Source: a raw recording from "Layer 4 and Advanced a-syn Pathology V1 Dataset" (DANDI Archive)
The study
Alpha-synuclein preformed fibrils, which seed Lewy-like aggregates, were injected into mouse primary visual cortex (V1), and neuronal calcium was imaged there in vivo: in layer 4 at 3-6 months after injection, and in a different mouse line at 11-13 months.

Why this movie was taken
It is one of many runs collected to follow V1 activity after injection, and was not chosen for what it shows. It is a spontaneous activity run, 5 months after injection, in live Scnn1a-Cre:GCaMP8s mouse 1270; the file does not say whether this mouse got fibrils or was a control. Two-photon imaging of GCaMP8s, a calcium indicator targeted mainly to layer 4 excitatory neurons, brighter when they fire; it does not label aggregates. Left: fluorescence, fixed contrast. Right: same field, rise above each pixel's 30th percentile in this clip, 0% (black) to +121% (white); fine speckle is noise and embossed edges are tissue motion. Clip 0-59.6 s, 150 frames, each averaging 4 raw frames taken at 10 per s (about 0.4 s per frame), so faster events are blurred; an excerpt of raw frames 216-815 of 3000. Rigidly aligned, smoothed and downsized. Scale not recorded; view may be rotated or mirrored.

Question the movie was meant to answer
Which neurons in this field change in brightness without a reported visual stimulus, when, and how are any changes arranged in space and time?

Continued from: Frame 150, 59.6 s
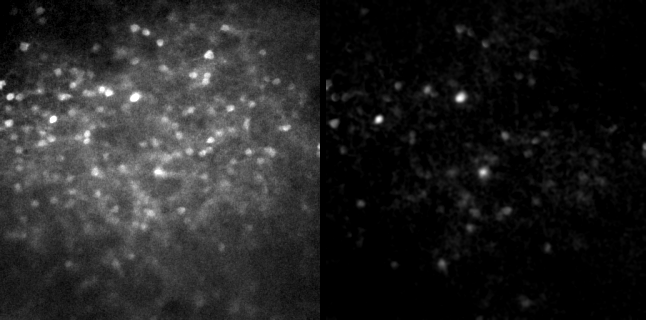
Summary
Excitatory V1 neurons, mostly in layer 4, fire under thalamic input, local recurrent excitation and behavioural state. Spiking admits calcium, which GCaMP8s reports. Without a reported stimulus, this network was sparsely active, and its activity kept moving between small sets of cells. A loose cluster brightened at 2.0-2.4 s, and near-silence followed by 6.0 s. Bouts with raised neuropil haze then came and went, for example at 8.0-9.6, 10.8-18.0, 23.2-24.4 and 26.8-31 s, with deep lapses near 6.0, 19.2, 26.0, 42.4 and 58.4-58.8 s and briefer ones near 10.4 and 35.2 s. Within bouts, neurons joined and left at different times. Some brightened for about a second, while others stayed raised for several seconds, probably through repeated spiking. Haze often faded before the active somata, as would happen if shared synaptic drive ebbed while calcium was still being cleared. No single event recruited most somata; even at the busiest moments, after about 45 s, roughly a tenth of the cells that ever brightened stood well above their surround at once. At 59.2-59.6 s weak haze and a few somata were rising again.

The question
The movie answers this partly. It shows clearly that individual neurons change: a neuron at the upper dim-zone border at 14.0-16.8 s, one on the opposite side at 32.0-39.6 s, the far-edge neuron at 40.0-47.2 s, an edge neuron at 45.2-56.4 s joined by its neighbour at 51.2-54.4 s, and two separated neurons from 54.4 s to the end. Activity is scattered, with occasional neighbouring groups (2.4, 16.0 and 36.0 s) and regional haze (17.6 and 41.6 s); no travelling wave is evident. Much of the haze moves together across the field. In layer 2/3 of mouse V1, stimulus-independent neuropil signals are likewise coherent over at least 200 µm (PMC5519560), but the deepest dips here include the dim zones, so focus or blood volume may contribute. Frames of 0.4 s cannot give spike order, the strongest cells reach the display's ceiling, and tissue motion weakens abrupt changes, for example at 10.0, 23.6-24.0 and 36.0 s. Each pixel's own baseline can hide cells active for most of the clip. Treatment is unknown, so nothing here can be attributed to alpha-synuclein.

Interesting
Two separated neurons rise, dip, recover and decline together from 54.0 to 59.6 s, and no other pair of responsive cells is as closely matched over the minute. They may share input or belong to one ensemble. Confidence is moderate, because the match rests on one episode with two cycles. Correlating them over the full 3000-frame run against shuffled data, with motion regressed out, would test this; holographic stimulation of one cell could test coupling.

Thin processes brighten with their somata at 14.0 and 25.2 s, and the same upper-side neuron shows them near 33.6 s and at 49.6-50.0 s. In the later burst they brighten with the soma and fade within about 0.8 s while the soma stays near the display's ceiling. Back-propagating spikes could load dendrites whose calcium clears quickly. Confidence is high for linked activity and low for mechanism. Faster imaging of soma and dendrite at high zoom would help.

The same central neuron is active near 13, 46, 57 and 59.6 s, and the same far-edge neuron near 13 and 40-47 s, each time with haze nearby at some point. Certain cells may be repeatedly recruited by local drive. Confidence is high for recurrence, low for cause. Neuropil-corrected traces with running and pupil records would test it.

